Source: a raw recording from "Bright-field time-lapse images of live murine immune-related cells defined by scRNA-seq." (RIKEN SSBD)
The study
Single live mouse cells were filmed, then isolated by an automated cell picker and profiled by single-cell RNA sequencing, which gave each cell its type. One set covers three cell lines (T cell, leukemia, hematopoietic progenitor); the other covers primary peripheral blood mononuclear cells (CD4+ T, CD8+ T and B cells).

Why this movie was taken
It is one of many recordings pairing a cell's label-free appearance over time with its sequencing-defined type; it was not chosen for any event. The target is a primary blood B cell; any other cell in view is of unknown type. No treatment, stimulus or control is recorded; medium, temperature and substrate are unknown. Imaging is greyscale bright field on an inverted Nikon Ti2-E, 20x objective, one focal plane: brightness is optical contrast and depends on focus, not a reporter. There are 30 frames, 1 min apart, 0 to 29 min. The field is a 32 x 32 µm crop, enlarged 4x to 400 x 400 pixels (0.08 µm per pixel), with fixed contrast and no averaging. The crop appears to be re-centred on the cell in each frame (inferred), so travel across the dish cannot be read, and neighbours or debris may shift because the crop moves.

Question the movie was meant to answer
What do this B cell's outline, size, internal texture and surroundings look like over 29 min, and does anything change?

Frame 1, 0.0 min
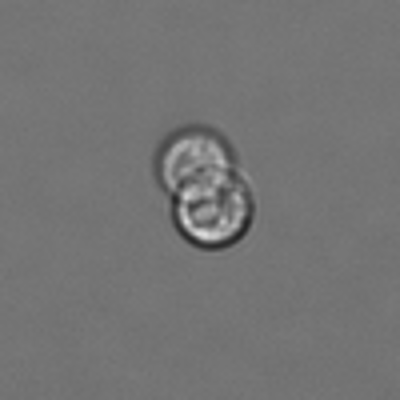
The system is a resting-type lymphocyte, a B cell taken from mouse blood, and here it is not alone: two round cells of similar size overlap, and the frame alone cannot settle which one was sequenced. In general, a circulating naive B cell is mostly nucleus, with condensed chromatin and a thin shell of cytoplasm. Cortical actin under the membrane, linked by ERM proteins, keeps it round. Antigen or chemokine signals can loosen that cortex so that the cell spreads, polarises or crawls. No such stimulus is recorded here, so the recording asks how the cell behaves at baseline over 29 min.

Both cells are now compact and rounded, about 6.5 to 7 µm across, as expected for small, unactivated lymphocytes. Neither shows a lamellipodium, uropod or bleb, and their smooth, continuous outlines argue against obvious membrane breakdown. The patchy interior probably reflects chromatin and organelles, but refraction and the overlap prevent naming them. The nearer-to-focus cell's rim crosses its softer-edged partner, so they probably lie at different heights, one partly resting on the other. They may be adhering or merely settled together; a recent division is possible but unlikely in resting blood cells.

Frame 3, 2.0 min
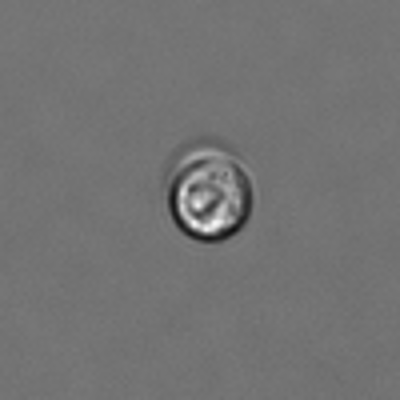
The two lymphocytes now overlap more deeply: their centres were about 3.7 µm apart, closed to about 2.2 µm in the first minute and are now probably a little under 2 µm apart, so only a crescent of the partner shows past the in-focus cell. The partner's edge blurs as it closes in, as expected if one sphere rolls or climbs over another and moves out of the focal plane. Thermal motion alone can carry a free sphere this size a micrometre or more in a minute, so the approach needs neither crawling nor attraction. Gravity would tend to roll an upper cell off, so weak surface adhesion may hold them together; slow crawling, rotation of the bound pair or fluid drift also remain possible. The crop hides which cell moved.

The in-focus cell stays round and about 6.5 to 7 µm wide, with no leading edge, so its cortex still holds it compact. Its interior has rearranged every minute, with two small dots now near the partner's side; the cell may be turning, or its organelles shifting, but light refracted through the changing overlap could do the same.

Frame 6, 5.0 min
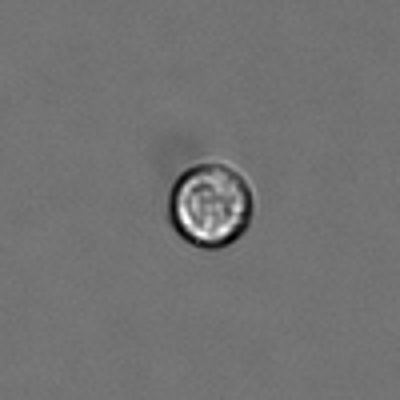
The two lymphocytes are no longer a visible pair, which weakens my suggestion that adhesion holds them together. The partner's crescent was already faint and blurred at 3 min and gone at 4 min, so it probably left the focal plane and then slipped away, by a route the frames do not show.

A different floating object then passes. While the partner's crescent is still visible at 3 min, the edge of an out-of-focus body is just entering on the opposite side, its centre about 18 µm away. A blurred shadow lies about 6 µm from the cell at 4 min, and at 5 min it has crossed to the partner's former side, about 4.5 µm from the cell's centre. These positions lie on a nearly steady course of about 9-12 µm per minute, so the shadow is probably not the partner. That pace, without a visible cell edge, fits something carried in the medium better than a crawling cell.

The in-focus cell remains round and about 6.5 to 7 µm wide, so contact and separation left no visible spreading or polarity. Its interior keeps rearranging without the overlap, so refraction through the partner cannot be the whole cause; probably the loosely attached cell is rotating, with organelle movement or small focus changes contributing.

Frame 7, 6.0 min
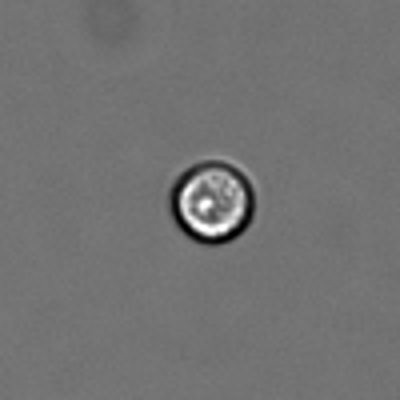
The B cell, if it is the in-focus one, now appears to stand alone, still rounded and unpolarised. The blurred shadow that lay about 4.5 µm from its centre is now about 17 µm away, further along nearly the same heading. It has moved about 12.5 µm in a minute, close to its earlier pace, as expected of one object drifting past in the medium. It passed without visibly changing this cell's outline, so there is no sign that the two interacted.

The cell stays about 6.7 µm wide with no protrusion, as expected if its cortex remains under even tension. Its mottled interior has given way to one compact bright spot off centre, with fine grains toward the opposite side. Rotation could have brought a refractile organelle or a different face of the nucleus into view. But the rim also became more even, so a small change in height, with the round cell focusing light like a lens, could explain the spot without any internal rearrangement.

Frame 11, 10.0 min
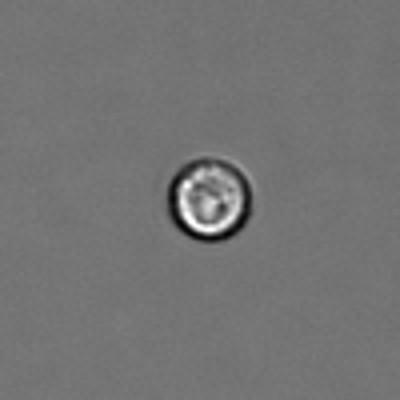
The B cell, if this is the sequenced one, holds a steady resting shape while its interior keeps changing from minute to minute. It stays round and about 6.5-7 µm wide with no lasting protrusion, so its cortex probably remains under even tension. There is no sign of swelling, blebbing or spreading, though bright field cannot prove viability. With the shadow gone since 7 min, no neighbour is visible to drive or distort the internal changes.

The compact bright spot was lost within a minute, and a bright point at the rim appears at 8 and 10 min but is not distinct at 9. A pale central patch also looks similar at 8 and 10 min, which fits rocking or small focus shifts better than steady reorganisation. For a free sphere this size in watery medium, thermal motion alone would typically turn it tens of degrees per minute, so passive rotation is enough to reshuffle the view; adhesion would slow it. Organelle movement may contribute, but nothing here requires activation.

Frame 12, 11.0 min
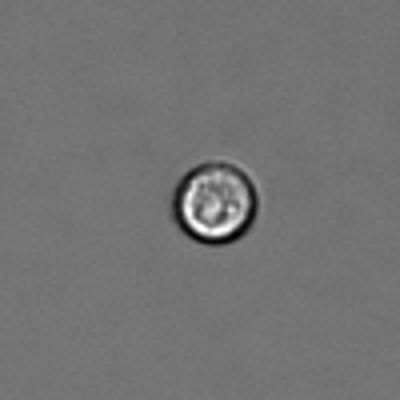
The B cell, if this is the sequenced one, stays at rest, and for once part of its interior can be followed across a minute. The pale central patch with a dark spot beside it persists, so the inside was not completely reshuffled. The dark spot and a faint pale spot near it both appear to shift about 0.6-0.8 µm in the same sense around the cell centre. If these are the same structures, nucleus and nearby organelles turned together by roughly 30°, as passive rotation of the whole cell would produce.

A rigid turn in the plane does not explain everything: the bright rim point is lost, while the pale spot becomes brighter. Tilt or a small height change could bring refractile material in and out of focus, and independent organelle movement remains possible. The outline is still round and about 6.8 µm wide, without spreading or a leading edge, so there is no visible sign of polarisation.

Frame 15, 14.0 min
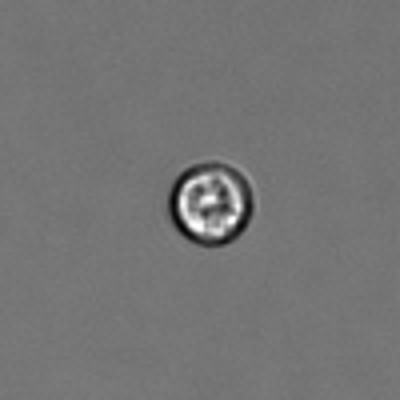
The B cell, if this is the sequenced one, briefly shows a short, narrow projection, then a slightly angular outline, and is round again by 14 min. At 12 min the projection extends about 1 µm from one side; it is not visible at 13. The interior at 12 min has turned back by about 20-25° and closely matches the view at 10 min, including the bright rim point. Because neither 10 nor 11 min shows a projection at that place, an in-plane turn did not simply bring it into profile. It may be a small actin-supported protrusion or a membrane tether; attached or passing debris could look similar. A single sighting cannot show growth or retraction.

By 13 min the interior has changed sharply and the cell measures about 7.0 by 6.5 µm, with a flattened flank ending in a blunt corner. A mottled patch lies just inside the rim beside that corner, about a quarter-turn from the projection's site, and remains at 14 min. Rotation could have carried the projection over or under the cell, but that link is a guess. There is no sustained leading edge, so the cortex may be locally active, or uneven, without overall polarisation.

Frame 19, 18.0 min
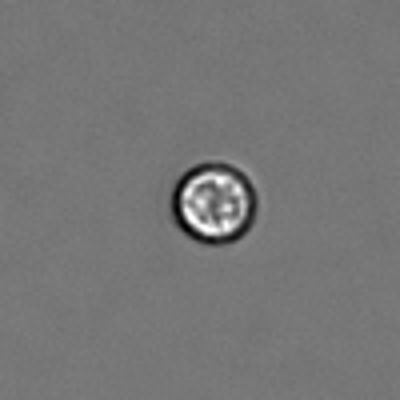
The B cell, if this is the sequenced one, remains in its resting form. It stays round and about 6.6 µm wide, and the projection seen at 12 min has not reappeared, so that brief feature did not lead to polarisation or crawling. Its interior still looks different each minute: a dark streak on one side at 15 min, a pale centre ringed by darker material at 16, and two pale spots split by a darker band at 18.

At 16 min a mottled patch again interrupts the bright inner margin, far around from the one at 14 min, with none distinct at 15 or 17. In lymphocytes generally, the centrosome, Golgi and many mitochondria gather beside the off-centre nucleus; such a cluster, turning in and out of focus, could look like this. If it is one region, it moved roughly 150° in two minutes, rather far for thermal rotation alone, so fluid motion may contribute, or these are different regions.

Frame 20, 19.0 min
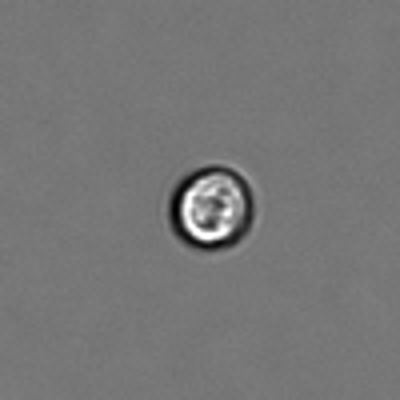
The B cell, if this is the sequenced one, becomes slightly oval again, as it did at 13 min but with a blunter, less angular outline. It measures roughly 7.0 by 6.6 µm, and the bright inner margin is narrowed more clearly than the outer edge. Its overall size barely changes, so this looks like a change of shape rather than swelling or shrinkage. A local rise in actomyosin tension, or a looser cortex at the ends, could produce it; so could an already uneven cell turning to show a different profile. Tilt, or movement during the exposure, could exaggerate it, as the rim is now unevenly thick.

A bright spot beside the dark central band stays in nearly the same place, so part of the interior may have been retained, though the rest is rearranged. No leading edge or uropod is visible, so one oval frame does not establish polarisation; persistence in later frames would strengthen that reading.

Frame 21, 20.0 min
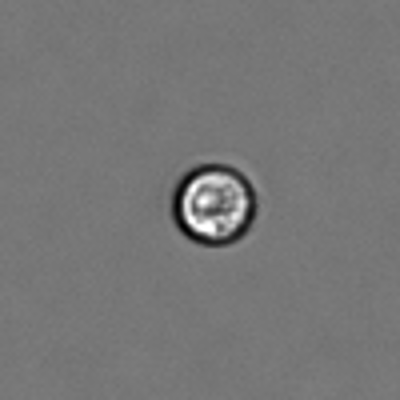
The B cell, if this is the sequenced one, is round again, about 6.7 µm across in both directions. The oval profile did not outlast one sampled minute, which weakens polarisation as its explanation. If the cell really deformed, its cortex restored an even shape quickly. In cells generally, cortical tension can relax a small distortion within seconds to a minute, so this would be ordinary elasticity. An uneven cell turning to show a rounder profile remains equally possible, and the interior offers some support. The bright spot and slanting dark band have given way to a broader pale spot above a differently oriented band, and no structure can be followed securely between the two.

A dark spot about 0.8 µm wide, next to a bright patch, now interrupts the inner margin, somewhat like the patches at 14 and 16 min. It could be part of an organelle cluster brought into focus, but its identity is a guess. No lasting protrusion or leading edge accompanies it.

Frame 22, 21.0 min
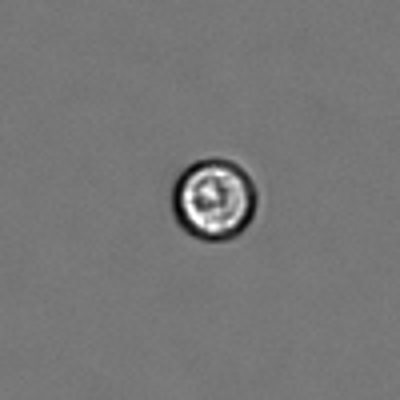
The B cell, if this is the sequenced one, keeps its resting form, and part of its interior can probably be followed again. The outline stays round at about 6.7 µm, so the oval profile at 19 min has now been absent for two samples, which makes sustained polarisation less likely still.

A pale patch just under 1 µm from the cell centre seems to persist, shifted about 0.5 µm around the centre without moving outward. If it is the same structure, it turned roughly 30°, within the range expected from passive rotation, though the interior as a whole matches only moderately. The dark material beside it changed from a broad band to a curve around the patch, so a simple in-plane turn is not enough; tilt, a focus change or real nuclear or organelle movement could add to it. The patch with finer grains on the opposite side also resembles the face seen at 6 min, turned by about 70°, so the same side of the cell may have come back into view.

The dark spot at the inner margin is lost and bright material lies there instead. The organelle cluster I suggested therefore remains unproven: it may have turned out of focus, or the spot was only a brief optical effect.

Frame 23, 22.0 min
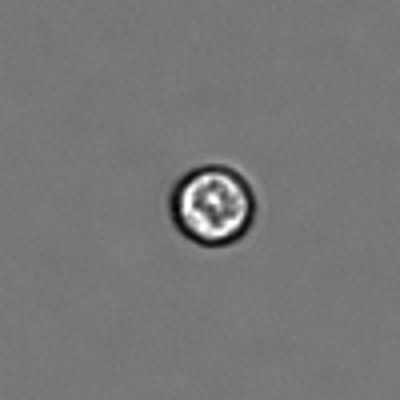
The B cell, if this is the sequenced one, stays compact at about 6.7 µm across, but one short stretch of its outline is now flattened, ending in a blunt corner. A mottled patch lies just inside that flank, as it did beside a similar corner at 13 min; patches at 14 and 16 min had no clear corner. An organelle cluster near the membrane, together with a locally uneven cortex, could produce both features. An irregular side of the cell turning back into view would look the same, and two sightings cannot separate them. Nothing protrudes, so this is not a leading edge.

The pale patch probably persists as a smaller bright spot, now about 0.6 µm from the cell centre. The dark material, previously curved around it on one side, now forms a lobed, broken ring reaching farther across the cell. The spot's inward shift fits tilt or a height change better than a simple in-plane turn. The lobes could be condensed chromatin clumps, common in resting lymphocyte nuclei, but without a DNA label that is a guess.

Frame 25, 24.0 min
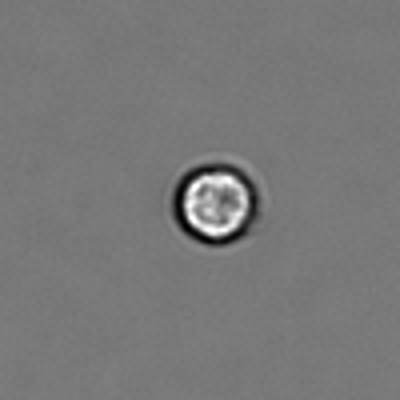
The B cell, if this is the sequenced one, remains compact and unpolarised, with small surface irregularities. It is round at 23 min and about 6.9 by 6.5 µm at 24 min. The flattened flank and blunt corner are softer at 23 min, then appear at 24 min on much the same side, this time without the mottled patch inside. That weakens my suggestion that an organelle cluster and an uneven cortex belonged together there. A slightly stiff or folded stretch of cortex turning in and out of profile could explain the recurrence, as could brief local tension changes.

Roughly a quarter-turn from that corner, a faint smudge now blurs the rim. It may be a small membrane fold or protrusion above or below the focal plane, or attached debris.

The pale spot with dark material around it sits on the other side of the centre at 23 min, and by 24 min a larger dark patch dominates. These cannot be matched securely. A slightly darker rim and fainter interior at 24 min could come from a small height change, so nuclear or organelle rearrangement is not required.

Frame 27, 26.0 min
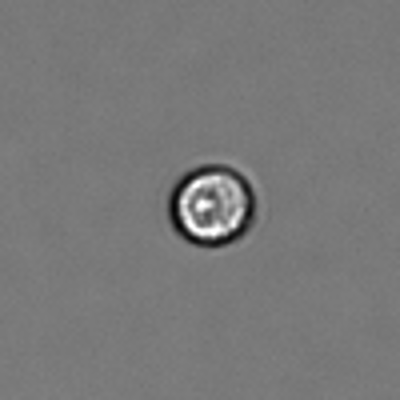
The B cell, if this is the sequenced one, stays compact and unpolarised while a two-zone face of its interior comes into view. It is slightly oval at both 25 and 26 min, about 6.9 by 6.4-6.5 µm, along much the same axis as at 24 min, so a mild unevenness of the cortex has lasted about two minutes. The rim smudge is gone by 25 min and the corner has softened by 26, so neither developed into a leading edge.

A pale spot ringed by dark lobes is visible at 25 min, with a grainy patch just inside the rim near the smudge's former site. By 26 min what is probably the same spot is brighter and lies about 0.4 µm farther from that patch, while the grainy zone spans a longer stretch of the inner margin. This closely resembles the view at 6 min turned by about 25°, and the one at 21 min turned by about 50°. The return of one face fits a stable interior turning with the cell better than a nucleus and organelles reshuffling each minute. The dark-ringed body may be the off-centre nucleus with clumped chromatin, and the grainy crescent cytoplasm crowded with organelles, but without labels that remains a guess, and focus change could contribute.

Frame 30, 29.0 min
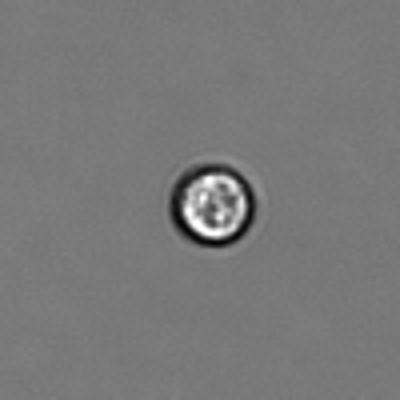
The B cell, if this is the sequenced one, ends the recording as it has spent nearly all of it: alone, compact and unpolarised. Its mean width is still about 6.7 µm, with no sustained swelling, spreading or leading edge over 29 min. It is most clearly oval at 28 min, about 7.0 by 6.5 µm along much the same axis as at 24-26 min, and rounder again at 29 min. A mildly uneven cortex, or an uneven cell seen from one side, could give this; there is no front or rear. That fits a resting lymphocyte under steady cortical tension, though a quiet outline does not prove viability.

At 27 min the bright spot probably persists, moved roughly 40° around the cell centre, with dark material more widely around it and the grainy crescent less distinct. The two-zone view is then lost: a slanting pale band separates dark masses at 28 min, and by 29 min several dark lobes surround two pale spots, with a mottled patch on the flank roughly opposite the former crescent. Tilting of a nucleus with clumped chromatin could give these views, but my nucleus-and-organelle reading stays unconfirmed. Passive rotation and small height changes remain the simplest explanation, and the earlier return of one face supports it; real organelle movement cannot be excluded at one frame per minute.

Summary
A resting B lymphocyte is mostly nucleus in a thin shell of cytoplasm, and tension in its cortical actin is generally what keeps it round. Here two rounded lymphocytes begin partly stacked (0 min), overlap more deeply by 2 min, and are no longer a visible pair at 4 min. A separate out-of-focus object enters at the edge of view at 3 min, while the partner is still visible, passes close to the cell at 4-5 min and is leaving at 6 min. Its steady course of about 9-13 µm per minute fits drift in the medium better than crawling.

The remaining cell, assumed to be the sequenced one, stays about 6.7 µm in mean width to 29 min without sustained spreading or polarity. Its outline departs from round only slightly: a 1 µm projection at 12 min, an angular profile at 13 min, an oval at 19 min, a flattened flank with a blunt corner at 22-24 min, and a mild oval at 24-26 and 28 min. Its interior looks different almost every minute, yet some views return. Passive rotation of a loosely attached cell, with small height changes, is probably enough to explain this, though organelle movement may contribute.

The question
The movie answers the question partly. Outline and size are clear: mean width is about 6.7 µm at 10, 18, 22 and 29 min, and even the most elongated views (13, 28 min) are only about 7.0 by 6.5 µm. Other B cells filmed in the same set plainly elongate or protrude, so this quiet outline is not a limit of the imaging. Its surroundings clearly change, from an overlapping partner (0-3 min) through a passing object (3-6 min) to no visible neighbour (from 7 min). Its texture also changes, as the differing bright spots and dark lobes at 10, 18, 22 and 29 min show, but one focal plane per minute cannot fully separate rotation or focus from internal movement. The frames alone cannot confirm B-cell identity, which cell was sequenced, or viability.

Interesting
First, the pair separated without visible spreading or polarity in the remaining cell. This could mean chance settling or weak, short-lived adhesion. I am fairly confident the partner left and that the later shadow was something else, but not why or how it left. Uncropped, faster imaging with flow controlled, with and without integrin blockade, would help.

Second, the outline was disturbed at 12-13, 19 and 22-28 min, with a flattened flank and corner beside a mottled patch at both 13 and 22 min. This could be low-level cortical activity in a resting cell, or one uneven side of the cell turning into view. Confidence in the shapes is moderate, in active contraction low. Imaging labelled actin and membrane every second in three dimensions, with and without myosin inhibition, could separate these.

Third, the interior sometimes seemed to move as one: it turned about 30° at 10-11 min and most of the way back by 12 min, and a face with one bright spot and a grainy crescent at 6 min appeared again, turned, at 21 and 26 min. These may be an off-centre nucleus and organelles turning with the cell. Confidence is moderate for rotation and low for organelle identity. DNA, mitochondrial and surface labels, tracked in immobilised and free cells, would test both.

